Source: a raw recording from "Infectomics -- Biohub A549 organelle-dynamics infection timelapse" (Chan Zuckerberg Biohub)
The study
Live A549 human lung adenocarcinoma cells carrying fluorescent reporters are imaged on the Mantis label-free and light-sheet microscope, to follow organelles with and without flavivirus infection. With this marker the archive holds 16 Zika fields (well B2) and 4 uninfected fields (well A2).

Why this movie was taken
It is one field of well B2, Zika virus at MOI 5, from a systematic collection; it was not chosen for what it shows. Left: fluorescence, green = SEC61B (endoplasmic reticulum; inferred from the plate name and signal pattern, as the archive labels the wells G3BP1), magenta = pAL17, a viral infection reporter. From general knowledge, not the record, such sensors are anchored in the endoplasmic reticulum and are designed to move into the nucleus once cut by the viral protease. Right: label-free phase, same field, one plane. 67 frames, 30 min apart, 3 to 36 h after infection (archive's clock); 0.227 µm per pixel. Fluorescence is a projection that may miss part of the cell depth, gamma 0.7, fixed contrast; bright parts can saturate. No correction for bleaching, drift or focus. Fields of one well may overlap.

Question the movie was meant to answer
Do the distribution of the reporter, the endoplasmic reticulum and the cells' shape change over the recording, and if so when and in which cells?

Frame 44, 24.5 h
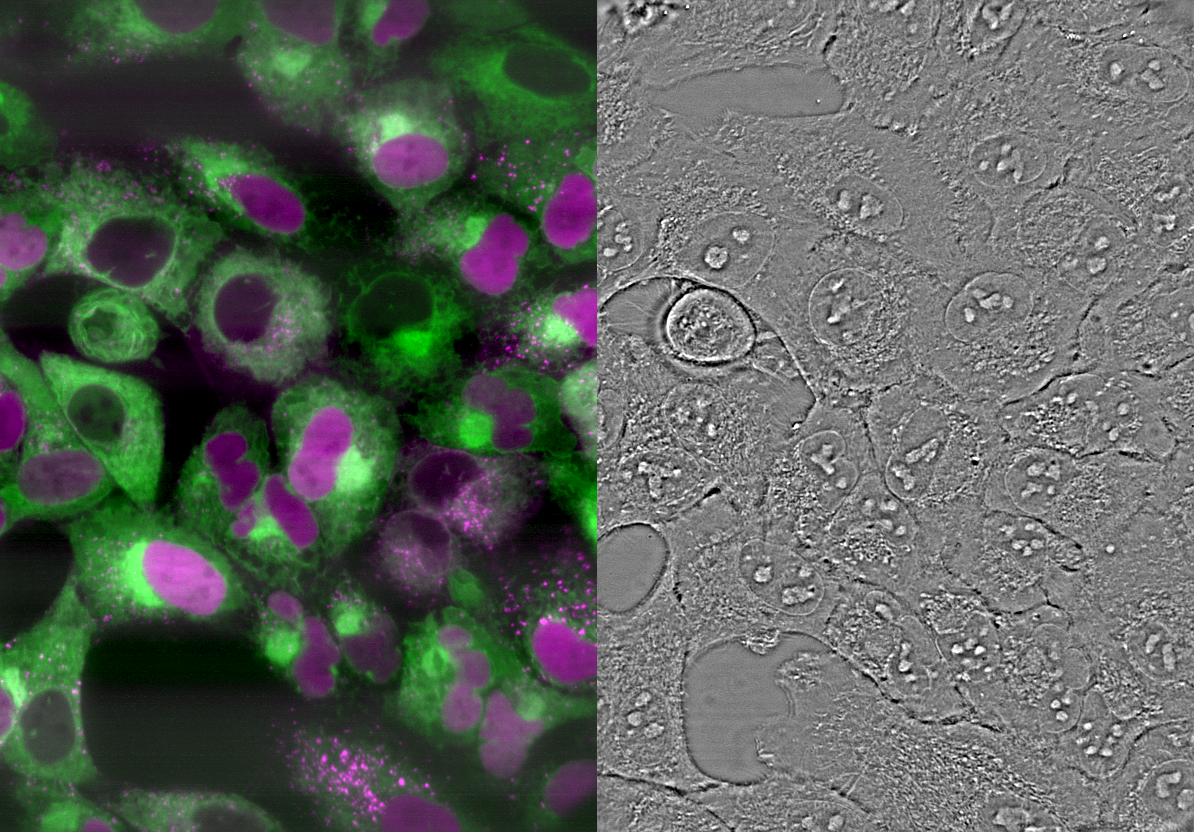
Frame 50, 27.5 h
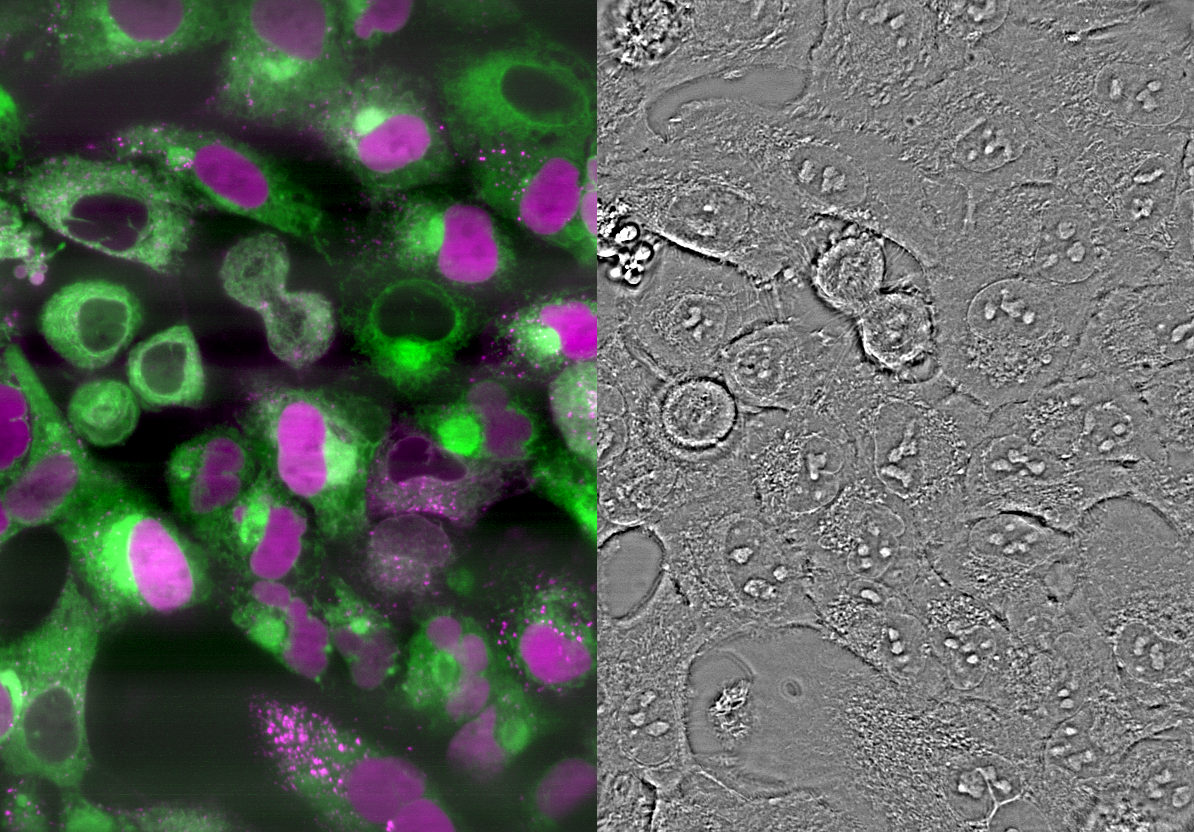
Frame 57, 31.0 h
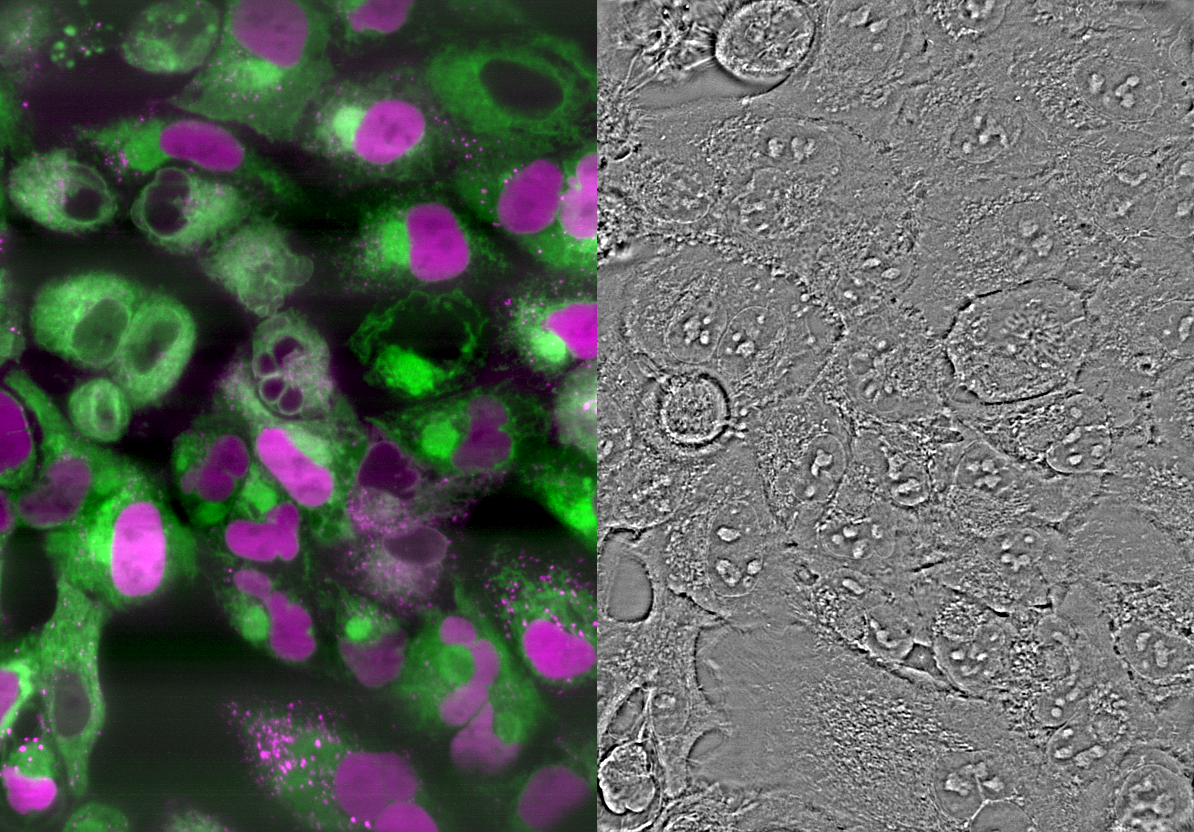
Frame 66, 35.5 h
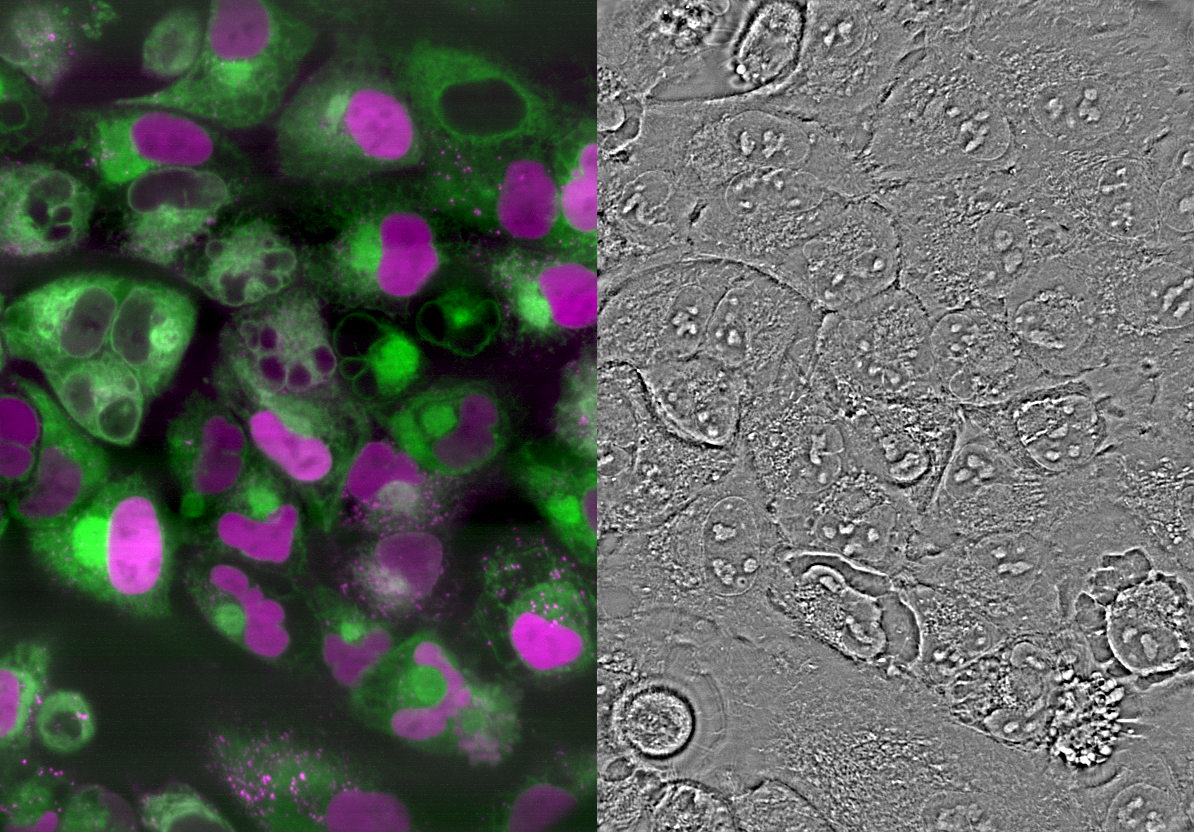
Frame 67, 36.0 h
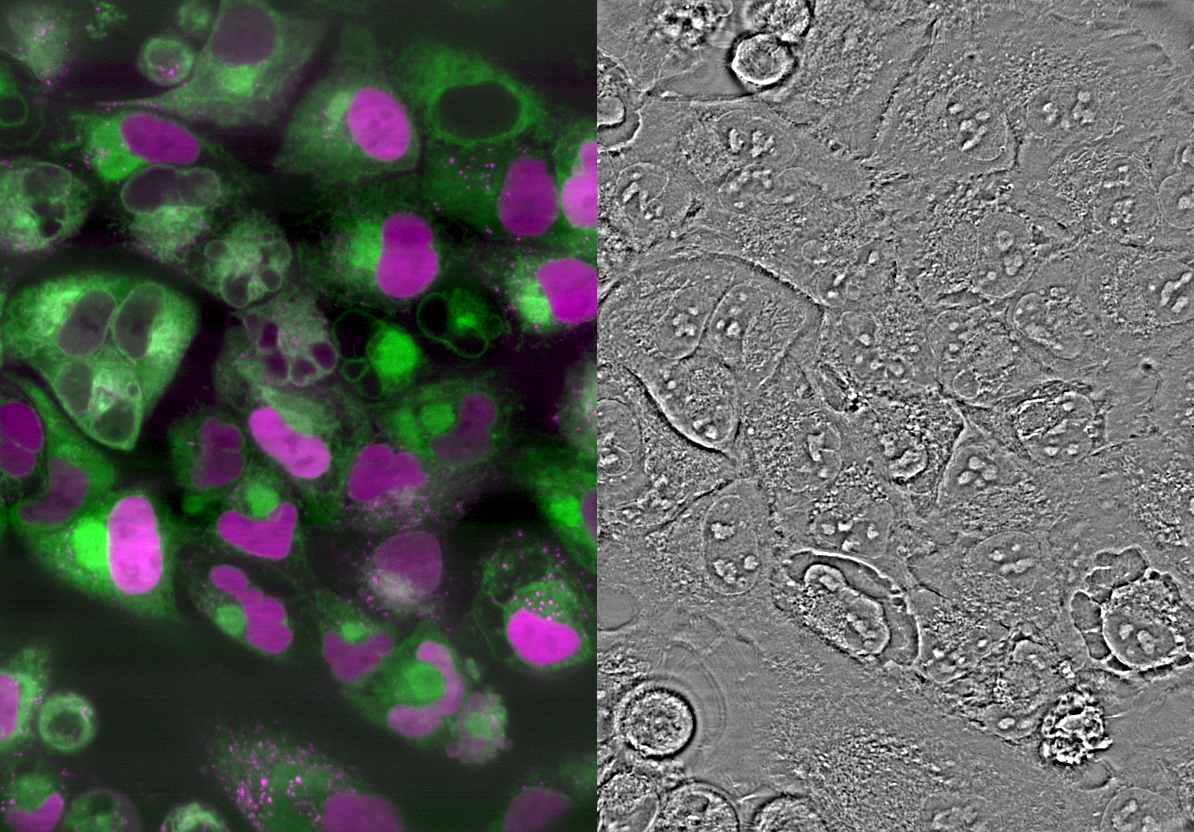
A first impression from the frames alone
Nuclei that had already closed seem to split into several ER-lined compartments during the hours after division. Frames: at 29.0 h the lower pale daughter shows mainly one C-shaped dark nucleus, but by 31.0 h it has about five SEC61B-lined compartments, which stay separate to 36 h. In the cell without reporter, the daughter farther from the central cell has one smooth oval nuclear rim at 33-34 h, then lobes at 35 h and separate small compartments at 36 h. Its sister gains fan-shaped partitions between 33 and 35 h. Inference: compartmentalisation may continue after the envelope reforms, by a weak lamina, traction on the nucleus or ER sheets growing inward, and not only by missegregation at mitotic exit as the notes assume. Multilobed nuclei in uninfected fields mean a viral cause is not implied.

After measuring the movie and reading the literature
One daughter nucleus appears to lobe after closing
In one of four daughter cells followed closely, the nucleus looked like a single smooth body for about two hours after division and then appeared as three lobes around a central spot; whether the lobes are separate, and why they form, was not tested.

Two things could not be tested. The projection has no depth, so lobes may be joined out of view; and there is no DNA, lamin or tubulin label, so no cause can be assigned.

Two large cells divide late in this Zika-exposed field, and their daughters end with lobed, SEC61B-lined nuclei. The first reader proposed that closed nuclei later split. One of the four daughters shows this clearly in projection.

That is the right-hand daughter of the cell without visible reporter. It has one smooth rim to 34.5 h, bends into a C around a bright SEC61B focus at 35 h, and reads as three compartments at 35.5 and 36 h, at every counting depth. The three-part state occupies only the last two frames. Its sister is probable: an internal strand gives two basins, then one, then a fan of at least three, with lobes visible in phase. The pale lower daughter goes against the idea: it has three or four compartments at 28 h, looks like one C at 29 h, and has four or five from 31 h. Its sister's bar-then-rosette series could be one shape seen from two sides.

Could the projection have produced this? For the pale daughters, quite possibly. For the right daughter a continuous series argues against it, but the area measurements do not settle it: the fixed-level area rises as the nucleus would on flattening.

Across the other movies, I zoomed into hand-picked divisions. One of eight uninfected divisions gave a daughter going from one crescent to two apparent compartments in 4 h; one of six infected divisions gave the clear case. The other fates were smooth recovery, immediate fragmentation, coalescence, lasting invagination, and pooling of nuclei after daughters re-fuse. Lobed nuclei of some kind occur in all five movies opened. So virus is not shown to be needed, and these counts are not rates.

The likeliest explanation for the right daughter is lobulation in early G1 around the centrosome, at about even odds against a pre-formed shape revealed later. Large mother nuclei (185-198 um2, against 132 um2 in a neighbour) hint at polyploidy, but a 237 um2 uninfected mother did not behave this way.

The nearest paper opened, PMC13672370, shows nuclear deformation growing in G1 after mitotic slippage, with microtubules at invaginations. What is left as new is a single, projection-limited case after an ordinary division. The record says nothing about it.

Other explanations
(a) Compartments set at mitotic exit and later revealed by flattening, rotation or focus: about 40% for the reporterless right daughter, about 60% for the pale daughters. For: septa at frame 51, then an apparent single C at 53; bar-then-rosette view; internal strand already present in the reporterless left daughter at frames 59-60; fixed-level area rises from frame 60 to 64. Against: smooth continuous series from oval to C to lobes in the right daughter.
(b) Multipolar division or missegregation giving compartments at once: seen in uninfected A_2_001000 frames 48-50 and infected B_2_003002 frame 31; about 10% as sole cause in the right daughter, because of the delay.
(c) Daughters re-fusing so that nuclei pool: seen in uninfected A_2_000000 frames 21-26 and infected B_2_000002 frames 41-50. The sisters here stay apart; under 5%.
(d) ER sheets growing inward and cutting the nucleus: not testable apart from lobulation with SEC61B alone. Against: invaginations in uninfected daughters persist for hours without dividing the nucleus. About 5-10%.
(e) Apoptotic fragmentation: cells keep nucleoli in phase to the end; under 5%.

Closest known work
Nearest: PMC13672370 (opened, passages). Newly tetraploid RPE-1 and other cells after mitotic slippage lose nuclear circularity and solidity during G1 in live H2B movies; microtubule bundles gather at invaginations just after envelope reformation. Same: nuclear deformation developing in early G1. Differs: slippage rather than division, and control diploid divisions there stayed stable. Left as new: one daughter of a two-way division in an undrugged A549 line going from one outline to three apparent ER-lined lobes.
PMC12669695 (opened, passages): Aurora A inhibition bends chromosome sets and nascent nuclei around NuMA-rich poles. Same bending; drug or depletion, and earlier.
PMC7072206 (opened, passages): excess TPX2 gives doughnut nuclei, often with centrosomes inside, from telophase. Same geometry, earlier.
Search abstracts only, not opened: PMC13327547 (progerin and cell division), PMC12863304 (paclitaxel in interphase), PMC5180086 (Zika and mitosis in neural progenitors). My searches returned nothing on delayed compartments in Zika-infected A549 cells.

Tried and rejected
Automatic counting alone: counts background and neighbours and misses dim lobes, so it was checked by eye, not blind. Constant outlined area as proof against flattening: dropped, because the outline level differs between frames and the fixed-level area rises. Monotonic splitting in the left daughter: dropped (two, one, then several). Virus as a needed cause: not supported, given one weak uninfected case. Mother nuclear size as a sufficient cause: counter-example. Infected-versus-uninfected rate: not attempted; one well each, hand-picked divisions, overlapping fields. The basin count was not run on the control divisions.

